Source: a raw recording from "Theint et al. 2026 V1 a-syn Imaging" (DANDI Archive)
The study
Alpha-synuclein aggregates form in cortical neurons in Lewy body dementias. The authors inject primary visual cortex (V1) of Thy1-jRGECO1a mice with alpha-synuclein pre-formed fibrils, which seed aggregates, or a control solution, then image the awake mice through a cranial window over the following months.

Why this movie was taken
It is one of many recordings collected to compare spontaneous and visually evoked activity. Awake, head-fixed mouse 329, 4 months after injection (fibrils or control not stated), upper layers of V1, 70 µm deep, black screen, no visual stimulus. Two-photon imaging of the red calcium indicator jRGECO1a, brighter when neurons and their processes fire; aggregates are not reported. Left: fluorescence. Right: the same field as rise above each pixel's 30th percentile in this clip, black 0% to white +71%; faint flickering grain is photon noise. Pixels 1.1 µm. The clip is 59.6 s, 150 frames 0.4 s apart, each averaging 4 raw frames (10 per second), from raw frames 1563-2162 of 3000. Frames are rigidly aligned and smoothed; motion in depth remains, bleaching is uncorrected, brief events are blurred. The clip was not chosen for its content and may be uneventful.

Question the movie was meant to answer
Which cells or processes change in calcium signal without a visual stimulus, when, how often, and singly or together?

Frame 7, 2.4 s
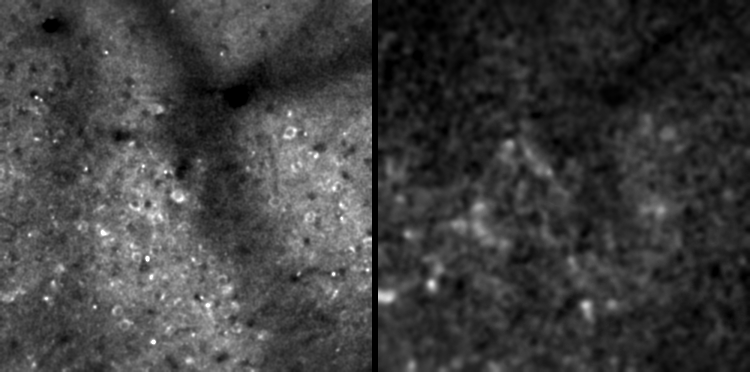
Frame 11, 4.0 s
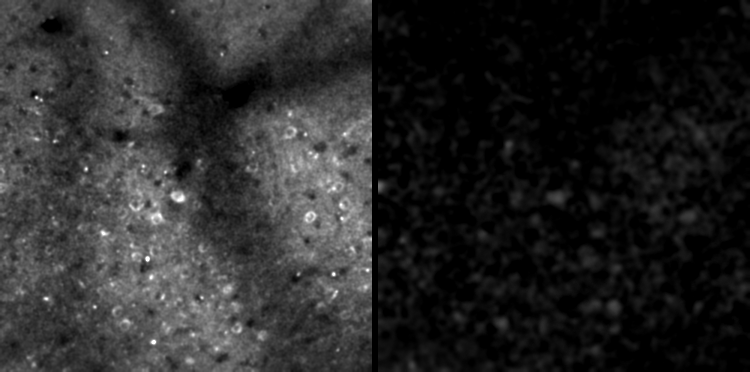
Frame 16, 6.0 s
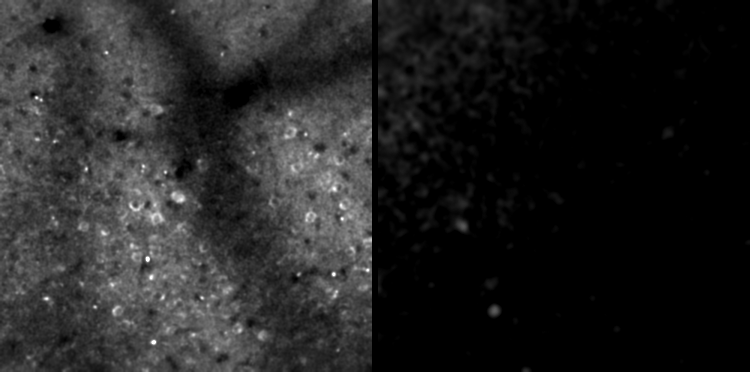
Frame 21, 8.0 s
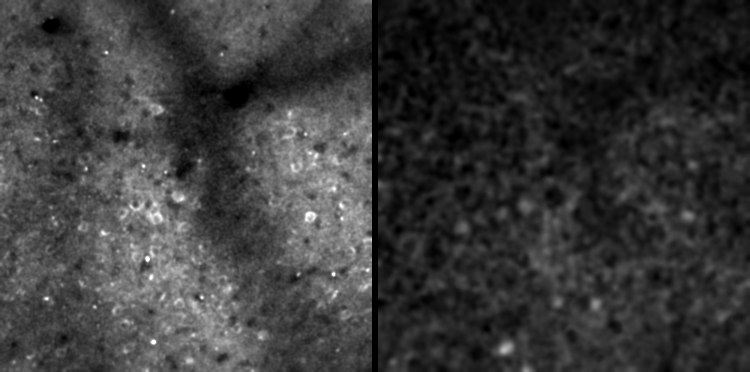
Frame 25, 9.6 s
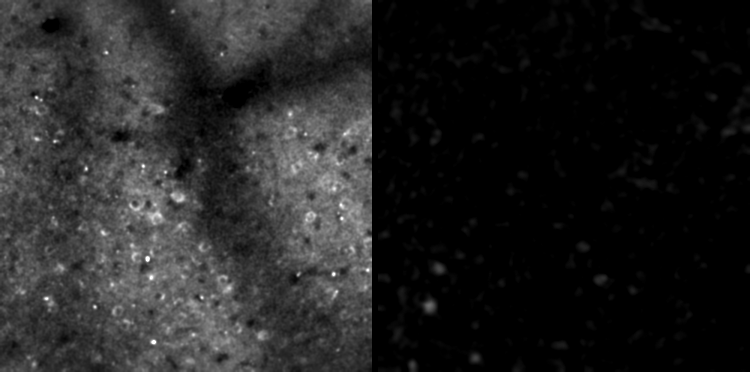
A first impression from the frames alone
A small set spanning the field re-forms across 50 s: near-left corner body with a close-margin soma and its neighbour. Frames: the corner body and the close-margin soma with its neighbour are raised together at 4.8 and 10.0 s, and again at 39.2 s (neighbour weak). The corner body's other rises, at 1.6, 52.4 and 53.2 s, coincide with only a faint spot at the margin soma's position. The 39.2, 52.4 and 53.2 s events fall when neuropil is low or at its lowest, so a shared neuropil wave does not easily explain them. The notes describe a corner set but do not link it to the margin soma. The link is conditional: the margin soma bursts at 48 s without an obvious corner partner. Inference: distributed neurons with common input, or spots that are branches of one neuron. Positions were matched by eye and no test was run.

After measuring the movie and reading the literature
Scattered neurons fired together three times
In one minute of recording from an awake mouse watching a black screen, three particular neurons, one of them over 200 micrometres from the other two, lit up together three times, but a trio this good is easily found by searching and the grouped firing behind it is ordinary for visual cortex.

Limits first. The first reader's preferred test on all 3,000 raw frames could not be run. Behaviour and treatment are unknown, and the claim was chosen by eye from one minute. Corrected for that search, the margin soma's link to the corner body fails (p=0.64), and 43% of shuffles contain an equally good distant trio with the corner body.

The coincidences themselves are real. The corner body (C), margin soma (S) and its neighbour (N) all exceed 4 noise units at 4.8, 10.0 and 39.2 s after neuropil removal. Motion, focus and extraction settings do not explain this. But S and N each join only 4 of C's 11 active runs. The faint S signal at 1.6, 52.4 and 53.2 s is not above chance (p=0.17), and 39.2 s is near median neuropil, not low. The argument from low-neuropil events therefore fails: at 52.4 s C is the only active cell.

What survives is a looser and differently composed group. C's strongest partners are (120,281) and (95,355); N is the strongest one beyond 200 µm, and S comes sixth. Of the eight best partners picked in the first half-minute, five are significant again in the second, including N; S is not, and one reverses. C-N correlation stays at 0.48 after population activity and brightness are removed, but its search-corrected p is 0.032, it does not stand out among all distant pairs, and its second-half support leans on 39.2 s and the last frame.

The cells are very probably separate neurons: S is ring-shaped, and C, S and N each rise without the other two. Shared input, connection and arousal are untested causes.

All five other movies opened, with the main one from three mice, show more distant correlated pairs than shuffles and carry-over between halves. That describes these six clips; this trio could not be sought elsewhere, since the same mouse's other movies do not align with this field.

Averaging over 0.4 s could make a short sequence look simultaneous, and a one-minute excerpt gives few events; neither would produce repeated pairing of the same places. There is no depth projection.

Scattered ensembles in spontaneous V1 activity are already established (PMC8376248). Only the identity of these cells is new. The source preprint could not be opened. This is an ordinary phenomenon, with the named trio over-read.

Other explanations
1. Broad population or arousal bursts that happen to include S and N: about 60% for S, 25% for N. FOR: 16 active cells at 4.8 s, C-S residual p=0.057. AGAINST: C-N survives population regression and five neuropil modes; 39.2 s has 8 active cells. Running, whisking and pupil are not in these files, so this is not excluded.
2. Selection by eye. FOR the trio: 43% of shuffles hold an equally good far triple with C; search-corrected C-S p=0.64. AGAINST any structure at all: 54 wide triples v 6-21 in 25 shuffles. About 10% for N, about 50% for the trio as a named unit; overlaps with rival 1.
3. Branches of one neuron: about 2%; S is a ring-shaped soma, and each spot has solo events. C's footprint is only 8.5 µm, so C may be a process or out-of-focus soma.
4. Depth motion or neuropil bleed-through: about 3%.
5. Frame averaging: each frame averages 0.4 s, so "together" can hide a sequence of up to 0.4 s. This cannot create the repeated pairing but could exaggerate synchrony.

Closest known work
PMC8376248 (Pérez-Ortega et al. 2021, passages opened). Same: awake mouse V1 layer 2/3, two-photon, spontaneous co-active ensembles, circular-shift surrogates, shuffle controls. Differs: GCaMP6, 5 min sessions, followed up to 46 days. Left as new: only these particular cells in a jRGECO1a mouse of unstated treatment.
PMC8643497 (2021, passages opened). Same: awake cortex after alpha-synuclein fibrils, pairwise correlations v circular shuffles. Differs: striatal seeding, somatosensory cortex; correlations raised during whisking, no group difference when stationary.
PMC11015011, PMC9197391: abstracts seen in searches only, not opened.

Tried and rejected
Rejected: single-neuron branches, lateral or depth motion, neuropil bleed-through.
Not possible: the reader's own test on 10 Hz raw frames (only this averaged 600 of 3,000-frame clip is available), behaviour, treatment, same-cell tracking, stimulus recordings.
Weak test: the split-half measure over all pairs barely detects a planted 8-cell group (0.05 v 0.013 unplanted in the main movie; undetected beyond its null limit in one, 0.025 v 0.022), and its negative control slightly passed the null limit in one movie (698: 0.035 v 0.032). The observed 0.105-0.251 are well above these, but small groups could be missed.
Against: counting consecutive-frame runs, C-A falls to p=0.21 and C-S to p=0.04, with C-N and the triple at the floor p=0.007; largest far-pair overlap is not above the count-preserving null (p=0.19 by frames, 0.053 by runs).

